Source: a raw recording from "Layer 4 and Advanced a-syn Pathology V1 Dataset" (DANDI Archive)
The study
The authors injected alpha-synuclein preformed fibrils, which seed Lewy-like aggregates, into mouse primary visual cortex (V1) and imaged neuronal calcium there in vivo, in layer 4 (3-6 months after injection) and, in another mouse line, at an advanced stage of pathology.

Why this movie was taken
It is one of many recordings, a spontaneous activity run from live Scnn1a-Cre:GCaMP8s mouse 1159, 4 months after injection. The file does not say whether this mouse received fibrils or was a control. Two-photon imaging; GCaMP8s, targeted mainly to layer 4 excitatory neurons, brightens when they fire and does not label aggregates. Left: fluorescence, fixed contrast. Right: same field, rise above each pixel's 30th percentile in this clip, 0% (black) to +86% (white); fine speckle is noise and embossed edges are tissue motion. Raw rate 10 Hz, 4 raw frames averaged per movie frame (0.4 s each); 150 frames, 0-59.6 s on the clip's clock, cut from raw frames 1354-1953 of 3000. Rigidly aligned and smoothed; bleaching not corrected. Scale not recorded; orientation may be rotated or mirrored. The clip was not chosen for its content and may be uneventful.

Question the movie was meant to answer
During a spontaneous run, which cells in this field change in fluorescence, when, how often, and separately or together?

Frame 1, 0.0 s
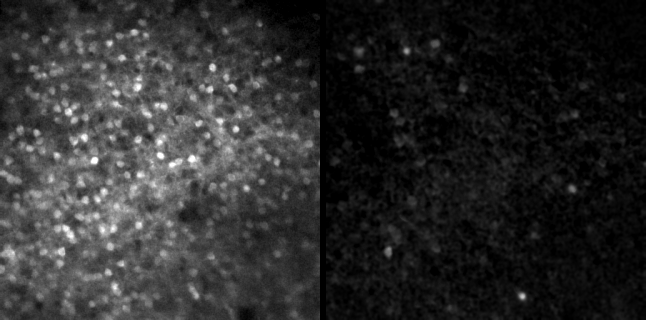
The tissue is layer 4 of mouse primary visual cortex, where densely packed, mostly small excitatory neurons receive thalamic input, excite one another, and pass signals mainly to layer 2/3, while local interneurons hold firing in check. When a neuron spikes, calcium enters through voltage-gated channels and binds GCaMP8s. Its fluorescence rises within tens of milliseconds and decays over a few hundred, so each 0.4 s frame blurs single spikes and mostly favours bursts. Hundreds of labelled somata sit in a hazy neuropil of dendrites and axons; the dark gaps among them are probably blood vessels. A soma that is bright in raw fluorescence may simply hold more indicator, so activity has to be read from the rise over each cell's own baseline.

The run asks how this circuit fires without a programmed stimulus, and whether cells act alone or together. Fibril-seeded synuclein could alter that balance, but this mouse's treatment is unknown and aggregates are unlabelled.

At the start the network is sparsely active: roughly a dozen scattered somata are above baseline, only a few strongly, while most cells and the neuropil stay near baseline. That argues against a population-wide event now, though one frame cannot show whether these cells are rising or decaying.

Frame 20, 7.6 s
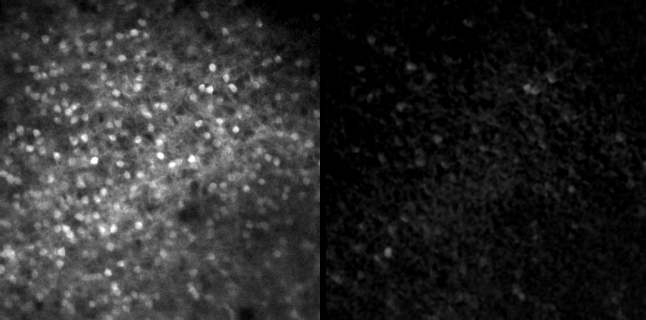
Individual neurons are firing in overlapping but staggered episodes, with no sign of a shared volley. The neuron nearest the bottom edge weakens, surges again at 2.8 s and then declines gradually until it is weak at 7.6 s. The one toward the right brightens sharply by 1.2 s, falls, and rises again around 6.0 s before fading. A central neuron appears at 4.0 s and has mostly faded by 5.2 s, while cells just right of centre and at the upper right rise briefly beside it. An upper-left neuron, weakly raised earlier, peaks at 6.4 s.

One lower-left neuron stays elevated throughout, strengthening at 2.8 s and again at 6.0 s. GCaMP8s has a half-decay of about 200 ms in mouse brain (PMC10060165), so this plateau probably reflects repeated spiking that keeps reloading calcium; slow calcium clearance could also contribute, and the movie cannot separate them.

The staggered timing suggests separate drive to a few cells, probably with inhibition keeping most quiet. Tissue motion accompanies a one-frame neuropil rise at 0.8 s and the fainter haze at 2.4-4.0 s, so neither is firm evidence of network activation.

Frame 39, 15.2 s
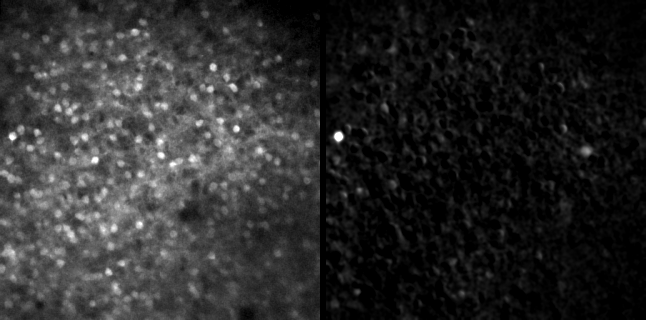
The network stays sparse, but several separate neurons overlap between 10.4 and 11.6 s. They start one after another: a neuron at the upper left rises by 10.4 s, one at the top right and the upper-right neuron by 10.8 s, and a soma at the lower-left edge peaks at 11.2 s, with a thin attached streak that may be its dendrite, while another lower down also rises. By 12.8 s the edge cell is near baseline, but the upper-left, top-right and lower cells remain weakly elevated, so their firing probably tapered rather than stopping at once. Shared input could have recruited this handful, but one coincidence could also be chance.

The lower-left plateau neuron keeps fading and is no longer distinct by 12.8 s, ending an episode of over 10 s.

A left-edge neuron, only faintly raised at 14.0-14.4 s, jumps almost to the top of the scale at 14.8 s and holds there at 15.2 s, probably with a strong burst. Its whole soma brightens in raw fluorescence too, so tissue motion does not explain it. A diffuse rise on the right is less certain.

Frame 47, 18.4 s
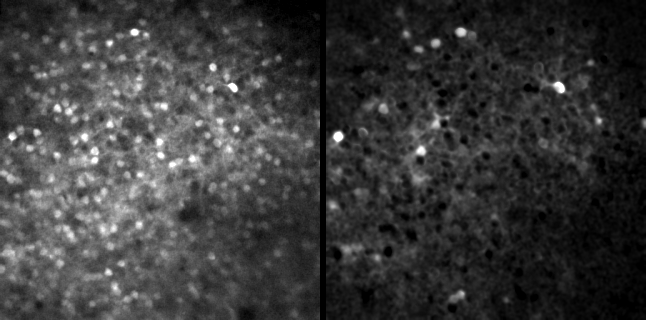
Neighbouring neurons now fire together: four somata along the upper edge brighten at 16.0 s, having been near baseline at 15.6 s. The strongest is already near the top of the scale, with a thin streak that is probably its dendrite, while the other three build to a peak around 17.2 s. All four then decline but remain elevated at 18.4 s. Their proximity and matched onset make shared input or local recurrent excitation more likely than chance, though one event cannot tell which.

The left-edge neuron stays active throughout, dipping to less than half scale at 17.6 s and returning to the top by 18.4 s, probably from renewed firing.

Activity then spreads to other sites. Several cells rise at 18.0 s, and at 18.4 s an upper-right neuron bursts strongly while a central pair brightens, with nearby processes. Neuropil also rises broadly, by about 17%, suggesting wider dendritic and axonal activity, but only about a dozen of some 260 somata are clearly active, so this is not a population-wide volley. Soma contrast has been about 5% low since 14 s, so a slow focus change could contribute to the haze here.

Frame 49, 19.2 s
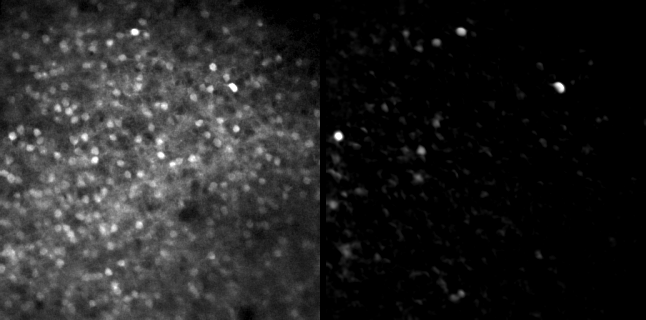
The brief widening of activity collapses, leaving a few neurons that keep firing. The left-edge neuron and the upper-right neuron stay at or near the top of the scale through 19.2 s. For the left-edge cell, that extends an episode of over 4 s, probably repeated bursts. The central pair instead weakens steadily, as calcium clears after a shorter burst, and the bottom-edge pair fades too. Of the four upper-edge neurons, the strongest remains clearly elevated, the second weakly, and the other two have fallen to about a quarter of the scale. Neurons that rose together are therefore falling at different rates, probably because their firing stopped at different times.

The neuropil falls below baseline within 0.8 s. With a half-decay near 200 ms in mouse brain (PMC10060165), GCaMP8s could follow the end of a shared pulse of input that fast. However, at 18.8 s a sixth of the labelled somata already sit below their own baselines while the neuropil is still raised, which fits a focus shift. Both may contribute; the persistent somatic signals remain convincing.

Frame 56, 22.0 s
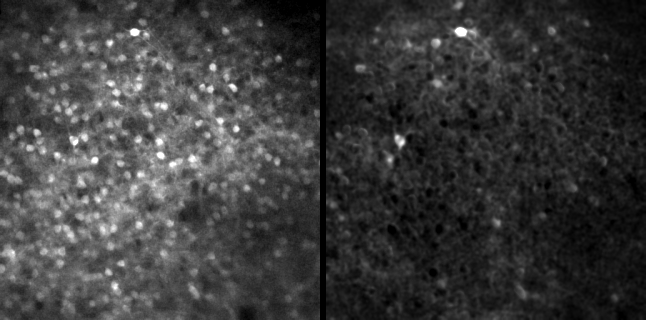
The earlier bursts wind down over about 2 s, and then a different set of neurons becomes active. The left-edge neuron falls steadily from the top of the scale to about a third by 21.2 s, and the upper-right neuron fades to a similar level by 22.0 s. GCaMP8s decays faster than this, so their firing probably tapered off. The strongest upper-edge neuron dims to about a quarter of the scale at 20.4 s, rebounds partly, then surges to the top at 22.0 s, probably with a new burst. The streak leaving it reappears, which supports a dendrite. Its left neighbour follows the same fall and rise, and a neuron at the extreme top border starts with them.

Also at 22.0 s, a left-central soma brightens abruptly with a smaller spot just below it, which was already faint at 21.6 s and may be its process or a second cell. A few weaker cells join.

Neuropil rises by about 17%. Nearly every soma rises too, by a median of 9%, and almost none drops below baseline as a simple loss of focus would cause, while sideways displacement is small. The dark holes are therefore mostly somata that rise less than their surroundings, and shared synaptic input is a plausible source, although movement in depth cannot be excluded.

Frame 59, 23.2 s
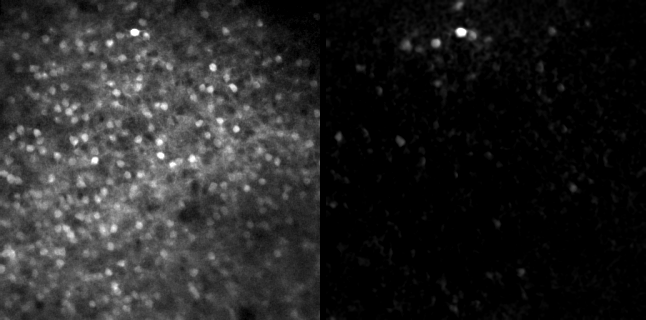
Activity contracts to the upper-edge group, where firing is sustained while most cells elsewhere fall quiet. The strongest upper-edge neuron stays at or near the top of the scale through 23.2 s, so it probably kept bursting, although saturation hides any modest decline. Its left neighbour holds a moderate signal, a soma farther left is also moderately raised, and one just to the right brightens by 22.8 s. The neuron at the extreme top border stays active as well. This second, staggered co-activation along the edge strengthens the case for shared input or local excitation, but does not distinguish them.

The left-central soma fades over about 1.2 s, as expected if firing tapers after a short burst. The spot below it is lost by 22.8 s, before the soma, leaving its identity open.

Neuropil falls stepwise to baseline over 1.2 s, a rate that decaying calcium signals in dendrites and axons could produce as input wanes. The streak leaving the strongest neuron fades with it while that soma stays bright; thin dendrites can clear calcium faster than somata, though a focus change could also contribute.

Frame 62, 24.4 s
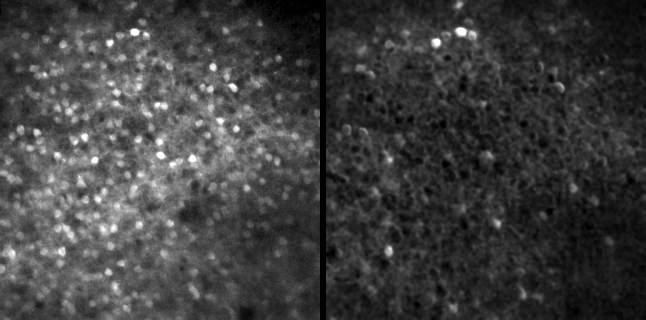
The upper-edge group keeps firing and then strengthens as activity reappears elsewhere. Its strongest neuron dips at 24.0 s and returns almost to the top of the scale at 24.4 s, extending this episode beyond 2 s, probably through repeated bursts. Its left neighbour holds a moderate signal until 24.0 s, then jumps to the top of the scale at 24.4 s; the cell just to the right and the one at the extreme top border strengthen with it. The soma farther left is nearly silent by 23.6-24.0 s before it rises again, so even within this group firing stops and restarts cell by cell.

The lower-left neuron that held the long plateau at the start brightens again, weakly at 24.0 s and strongly at 24.4 s, in raw fluorescence too, so it probably fires in recurring episodes. A few weaker spots appear, but crescent-shaped rises on several somata may be displaced edges rather than firing.

Neuropil rises at 24.0 s and reaches about 20% at 24.4 s, with almost every soma rising slightly and none clearly falling. That favours a real, diffuse signal, such as shared input, over simple defocus. Running can raise visual responses in V1, but layer 4 excitatory cells hardly responded to it in darkness (PMC5030095), and neither running nor lighting is recorded here.

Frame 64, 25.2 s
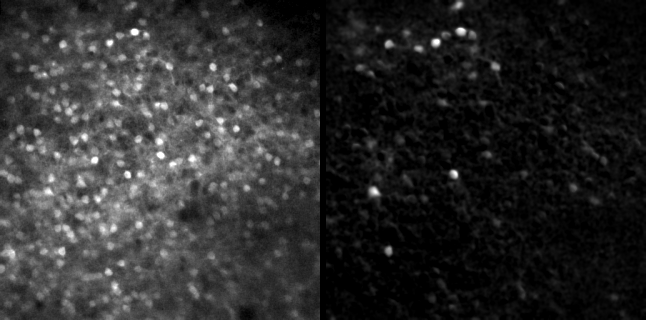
Firing spreads along the upper edge and to a few distant neurons, making this the broadest clear co-activation of that group so far. By 24.8 s its leftmost soma jumps to the top of the scale and the cell between it and the already active pair brightens. All stay raised at 25.2 s, though the leftmost and the strongest neuron are beginning to dim. A third joint episode here makes chance less likely, but shared input and local excitation remain unresolved.

Also at 24.8 s, a left-central neuron that had begun to rise at 24.4 s bursts to the top of the scale, while a central neuron rises and strengthens further by 25.2 s. A soma to the right of the upper-edge group brightens with a thin streak, probably its dendrite. The lower-left neuron peaks at 24.8 s and is weaker by 25.2 s.

Neuropil falls from about 19% to 4% within 0.4 s, two half-decays of GCaMP8s in mouse brain (PMC10060165), so the end of a brief shared input could produce the drop and no focus change is required. About 14 of some 260 somata are clearly active at the peak, and most outlast it; this is wider recruitment, but not a population-wide volley.

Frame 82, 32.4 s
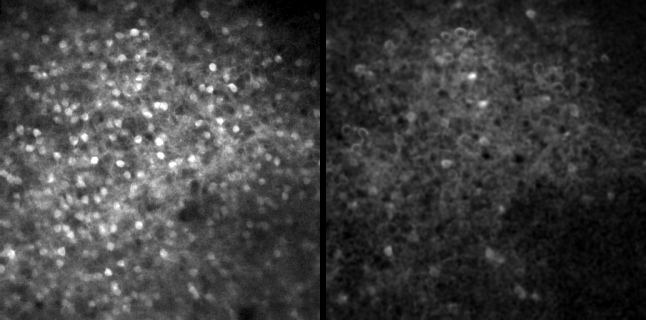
The co-activation pauses, renews once and then winds down cell by cell, leaving a quiet spell before different neurons fire. After a low at 26.0 s, two upper-edge neurons, the left-central and lower-left neurons and the strongest upper-edge cell rise again at 26.4-27.2 s, while the neuron at the extreme top border climbs to its own peak at 26.8 s. The leftmost upper-edge neuron does not rejoin. The others then fade over 2-3 s. Such slow declines exceed GCaMP8s decay, so firing probably tapered separately in each cell.

A left-central pair is bright by 28.8 s and weaker by 30.0 s, when almost no cell stands out. An upper-central neuron flashes at 29.6 s only. The neuropil is below baseline at 30.0 s, so the silence includes the processes around the cells.

At 32.4 s that upper-central neuron and one below it are bright, probably bursting, and a few others are weaker. Neuropil, after a small rise at 31.2 s that had fully subsided, jumps at the same time, by 25-30% across the upper field but only about 10% toward the sparsely labelled lower right. Shared input to the densely labelled region could do this; almost no soma falls below baseline, so simple defocus does not explain it, though the upper-edge cells show only raised rims.

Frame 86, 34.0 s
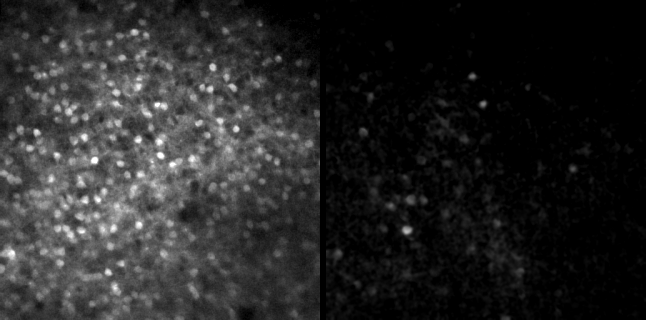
Activity passes from the upper-central neurons to a small lower-left cluster, again without recruiting most of the network. Of the upper-central pair, the upper cell is already fading by 32.8 s while the lower one peaks then. Both are still moderately raised at 34.0 s, so probably their firing tapered rather than stopped. A right-hand neuron that brightens at 32.8 s also persists weakly.

Tissue movement at 33.2 s gives nearly every soma a bright and a dark edge, hiding the onset of the next events. By 33.6 s a lower-left neuron is strongly active, with a weaker pair just above it, and all three remain raised at 34.0 s once the displacement has settled, which supports real firing. An upper-right neuron and a left-edge neuron also brighten but fade within 0.4 s, consistent with brief bursts, though movement makes these less certain.

Neuropil drops below baseline by 34.0 s, most completely toward the upper right. That uneven loss could reflect tissue tilt or defocus as well as reduced input.

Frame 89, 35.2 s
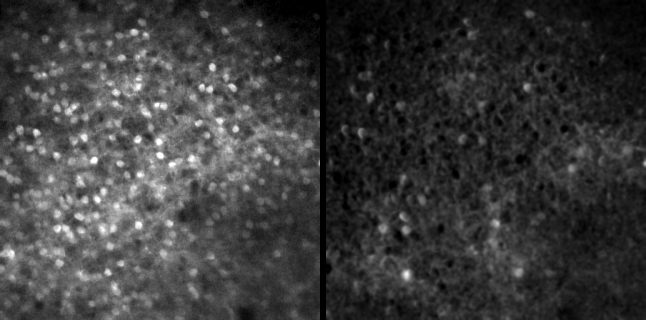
The lower-left cluster winds down while activity moves to other neurons nearby, continuing the cell-by-cell turnover. Its strongest neuron falls to about a third of the scale by 34.8 s and recovers slightly at 35.2 s, too slowly for GCaMP8s decay alone, so its firing probably tapered. The pair above it fades sooner. The upper-central neurons also fade slowly, the upper one with a brief rebound at 34.8 s. The soma immediately left of the strongest neuron is faint at 34.4 s and brightens clearly at 35.2 s.

Two neurons nearer the bottom edge are faintly visible at 34.4 s, before any broad haze. At 35.2 s the left one nearly reaches the top of the scale, probably as firing intensifies into a burst, while the right one and a lower-central neuron rise more modestly in the same frame. A common drive to these four cells is plausible, but one event cannot show it.

Neuropil stays near baseline until 34.8 s, then rises abruptly at 35.2 s, by over 20% low in the centre and toward the right but only about 11% at the upper left. Almost no soma falls below its baseline, so dark holes are mostly cells that rise less than their surroundings. Shared synaptic input could explain a rise centred near the newly active cells, although movement in depth is not excluded.

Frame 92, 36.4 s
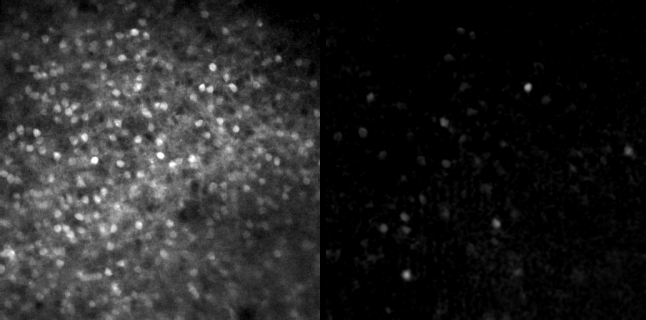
The network contracts to a few separately firing neurons as the broad neuropil rise ends. The left of the two neurons near the bottom edge intensifies to the top of the scale by 35.6 s, holds near it at 36.0 s and weakens at 36.4 s, probably as a burst tapers. Its right-hand partner instead fades almost to baseline by then, so the two emerged together but were not driven equally.

An upper-right neuron climbs from a modest signal at 35.2 s almost to the top of the scale by 36.0 s and is about half as bright at 36.4 s, probably a burst lasting about a second. A lower-central neuron peaks around 35.6 s and declines slowly, while three lower-left somata lose signal unevenly.

Neuropil stays raised at 35.6 s, falls by about half at 36.0 s and reaches baseline by 36.4 s. That stepwise fall is slow enough for calcium clearing from processes as shared input fades, and somata keep their contrast while it is raised, so a focus shift is not needed, though not excluded. The upper-edge pair shows mainly crescent-shaped rims, so renewed firing there is unproven.

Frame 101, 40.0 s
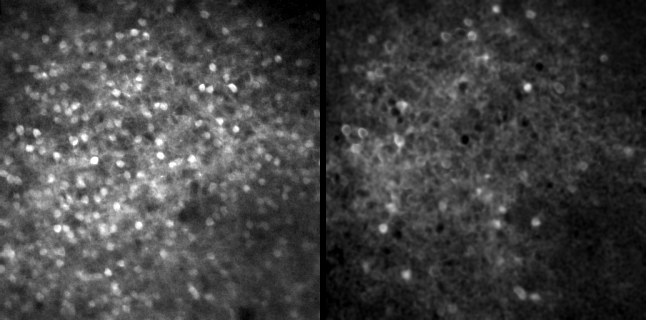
A quiet spell gives way to renewed firing, first in neurons that were already active and then in a wider set. The upper-right neuron fades to a weak signal at 37.2 s, climbs back near the top of the scale by 38.8 s and is bright at 40.0 s, probably with a second burst. A lower-left neuron from the earlier cluster likewise fades and recovers between 38.0 and 38.8 s. The left neuron near the bottom edge never falls to baseline, so its episode now nears 5 s, probably through repeated spiking. These signals survive the low neuropil at 39.2 s, which makes renewed firing there convincing.

At 40.0 s about 11 further somata rise together, including cells at the left-centre, along the top, low in the centre and near the bottom edge, bringing the active total to about 16 of some 260. Neuropil rises with them, by 15% toward the lower right and 27% at the upper left. Sideways displacement is small in this frame, and almost no soma falls below its baseline; even the darkest central hole is a soma that stays level while its surroundings brighten. A shared input is therefore more likely than defocus to explain this broad but still partial recruitment, although its source is unknown and some out-of-focus light probably contributes.

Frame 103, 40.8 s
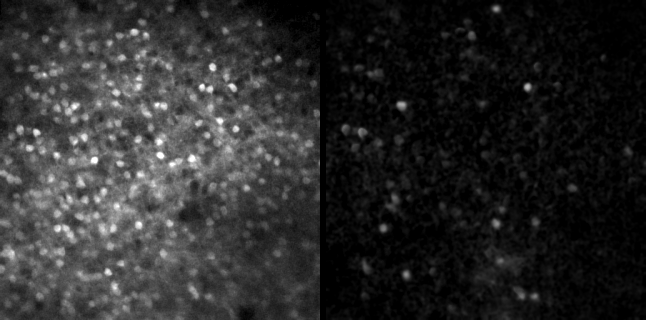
The broad recruitment ends within a second, leaving a smaller set of neurons that keep firing. The upper-left neuron, moderately raised at 40.0 s, peaks at 40.4 s and still holds about half its signal at 40.8 s, probably after a short burst. The upper-right neuron also stays strong, while a lower-central soma and several cells nearer the bottom edge remain raised, consistent with continued spiking in separate cells.

The left-edge pair, seen as rings at 40.0 s, carries signal across both somata at 40.4 and 40.8 s, so these two cells were probably active too. The left-central soma instead fades almost to baseline, as expected after a brief rise.

Neuropil holds at about 22% through 40.4 s and drops to 3-4% by 40.8 s. A fall of that size in 0.4 s is close to what GCaMP8s, with its 200 ms half-decay in mouse brain (PMC10060165), would show if a shared input stopped, and most of the cells recruited with it outlast it. A faint lower-central patch also persists. It could be local dendritic or axonal activity, or an active cell just out of focus.

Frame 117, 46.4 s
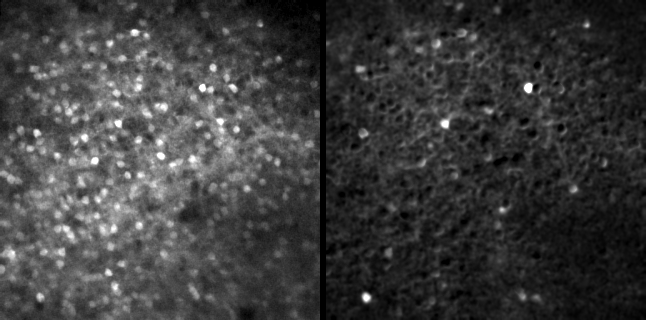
After a brief lull, firing resumes as long episodes in a few separate neurons. By 41.6 s the upper-right neuron is weak, but it bursts to the top of the scale at 42.4 s and stays active, fluctuating, through 46.4 s. A neuron near the lower-left edge jumps from near silence to the top of the scale in the same frame, 42.4 s, and remains active throughout, dipping at 44.4 s. Both outlast GCaMP8s decay many times over, so each probably spikes repeatedly. The upper-left neuron fires a second short burst at 42.4 s and fades by 43.6 s.

Several upper-edge neurons also switch on at 42.4 s and hold weak, overlapping signals, adding modestly to the case for shared drive there; the cell just right of the group stays raised throughout. A neuron farther left strengthens from 44.4 s to a strong peak at 46.0 s.

A left-central neuron starts to rise at 46.0 s and is near the top of the scale at 46.4 s, in raw fluorescence too. Neuropil rises at 42.4 and 46.4 s, most at the upper left. These frames are displaced by about half a pixel width, which accounts for many rims, but somata do not fall below baseline as in defocus, so part of the rise probably reflects shared input. Only 10-14 somata are clearly active at either time.

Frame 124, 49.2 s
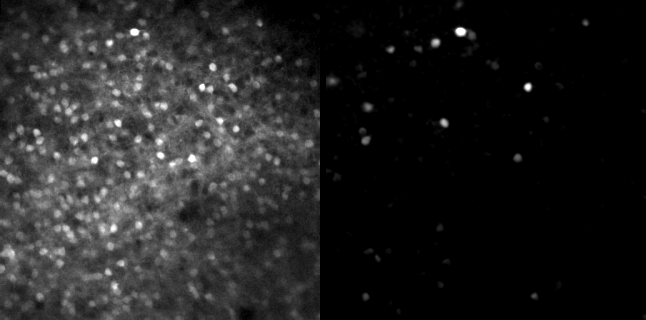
The upper-edge group is recruited together again while neurons elsewhere sustain or renew long episodes. Its strongest neuron, only a rim at 46.4 s, brightens by 47.2 s and holds at the top of the scale from 48.0 s, probably with repeated bursts. The streak running from it appears at the same time, again fitting an active dendrite. Its left neighbour strengthens, the cell to its right is raised by 48.0 s, and a soma farther left joins at 48.8 s. This recurrence makes chance still less likely, but the stagger does not separate shared input from local excitation.

The upper-right neuron stays intense. The left-central one dips at 46.8 s and recovers by 47.2 s, suggesting a second burst, whereas the lower-left neuron wanes. The top-right neuron that fired near 11 s holds a moderate signal for over 2 s, a neuron near the bottom edge bursts around 47.2-47.6 s, and left-edge cells join by 48.8 s.

Neuropil clears from the lower right by 47.6 s but stays 15-19% raised at the upper left until 48.8 s, next to the firing upper-edge group, and clears everywhere by 49.2 s, taking the streak with it. That gradient fits local dendritic and axonal activity around the active cells, though tissue tilt could contribute.

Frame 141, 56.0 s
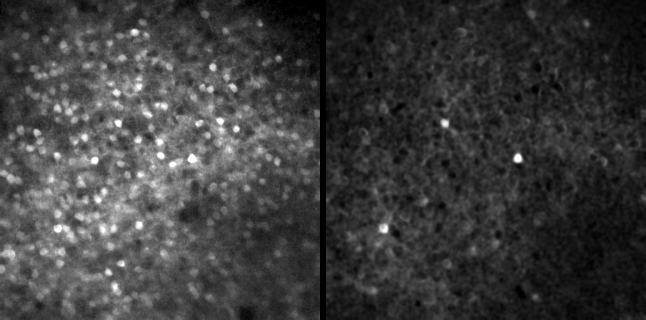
Firing narrows from the upper-edge group to two central neurons, and a lower-left cell then joins them. The strongest upper-edge neuron and its neighbours dim through 51.6 s and are nearly at baseline by 53 s. The upper-right neuron stays at the top of the scale until 51.2 s and then ends its long episode within 2 s, and the top-right neuron, after a second peak around 50.8 s, fades with it. This overlapping decline fits the loss of a common drive, although local excitation could collapse similarly.

The neuron just right of centre instead strengthens to the top of the scale by 50.0 s. It never reaches baseline in these frames, weakens to about 40% of scale at 54.4 s and is intense again at 56.0 s, probably through repeated spiking. The left-central neuron falls almost to baseline at 52.8 s, recovers partly at 53.2-53.6 s, falls silent again at 54.4 s, and then bursts to the top of the scale by 55.2 s. These are at least two separate bouts of firing.

At 56.0 s the lower-left neuron that was active around 35-41 s jumps from silence to a strong signal, in raw fluorescence too, probably bursting. Neuropil rises by about 18% around all of them, with somata rising slightly rather than dropping out. That fits shared input better than defocus, but only about half a dozen cells are clearly active.

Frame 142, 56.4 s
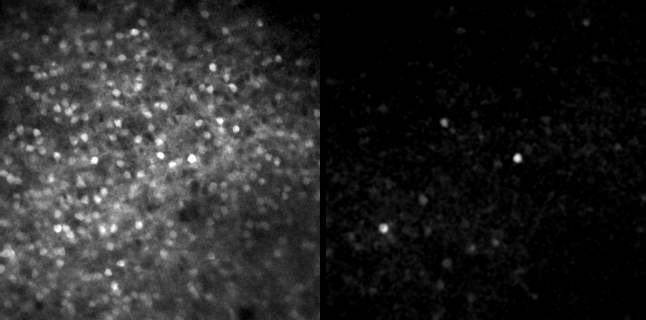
The three strongly active neurons outlast the broad neuropil rise but are not all driven for equally long. The neuron just right of centre stays near the top of the scale, so it is probably still spiking repeatedly. The lower-left neuron also holds most of its signal, now filling the soma evenly, which supports the burst inferred at 56.0 s. The left-central neuron drops to a moderate level within 0.4 s, as expected if its burst stopped or tapered and calcium is being cleared.

A soma between the left-central and lower-left neurons, with a few nearer the bottom edge, remains weakly raised, consistent with modest firing.

Neuropil falls from about 18% almost to baseline, least completely in the lower half, where the lower-left neuron is active, and the dark holes and rims disappear with it. GCaMP8s clears about three-quarters of its signal in 0.4 s in mouse brain (PMC10060165), so fading synaptic input could account for most of this drop, though movement in depth could add to it. The thin streaks beside the left-central and lower-left neurons are mostly lost as well, so dendritic activity there remains uncertain.

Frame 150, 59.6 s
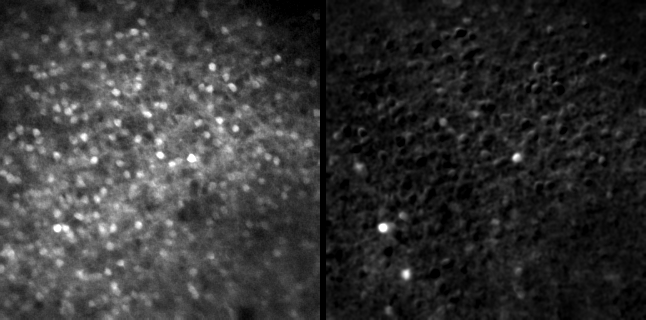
The network ends as it began, with a few separate neurons firing. The lower-left neuron stays active throughout and reaches the top of the scale at 59.6 s, probably through repeated bursts. The left neuron near the bottom edge re-emerges at 56.8 s and builds to a strong, sustained signal by 58.4 s. These two were also active together around 35-41 s, so they may share a drive. The neuron just right of centre instead wanes to about a quarter of the scale by 59.2 s, then jumps back, probably with a new burst, though displacement could exaggerate the step. The left-central neuron is nearly silent by 57.6 s, recovers at 58.4 s and declines again, while a left-side neuron joins weakly at 59.2 s.

Neuropil rises again at 58.4 and 59.6 s, in displaced frames, so those rises are less certain.

Across the minute, most active cells fired in staggered, often multi-second episodes, with four or five clearly active at a typical moment. The upper-edge group repeatedly fired together, and the lower-left and bottom-edge pair did so twice; brief wider recruitment accompanied some neuropil rises, but never most of the network. The drive is unresolved, and with treatment unknown none of this can be attributed to synuclein.

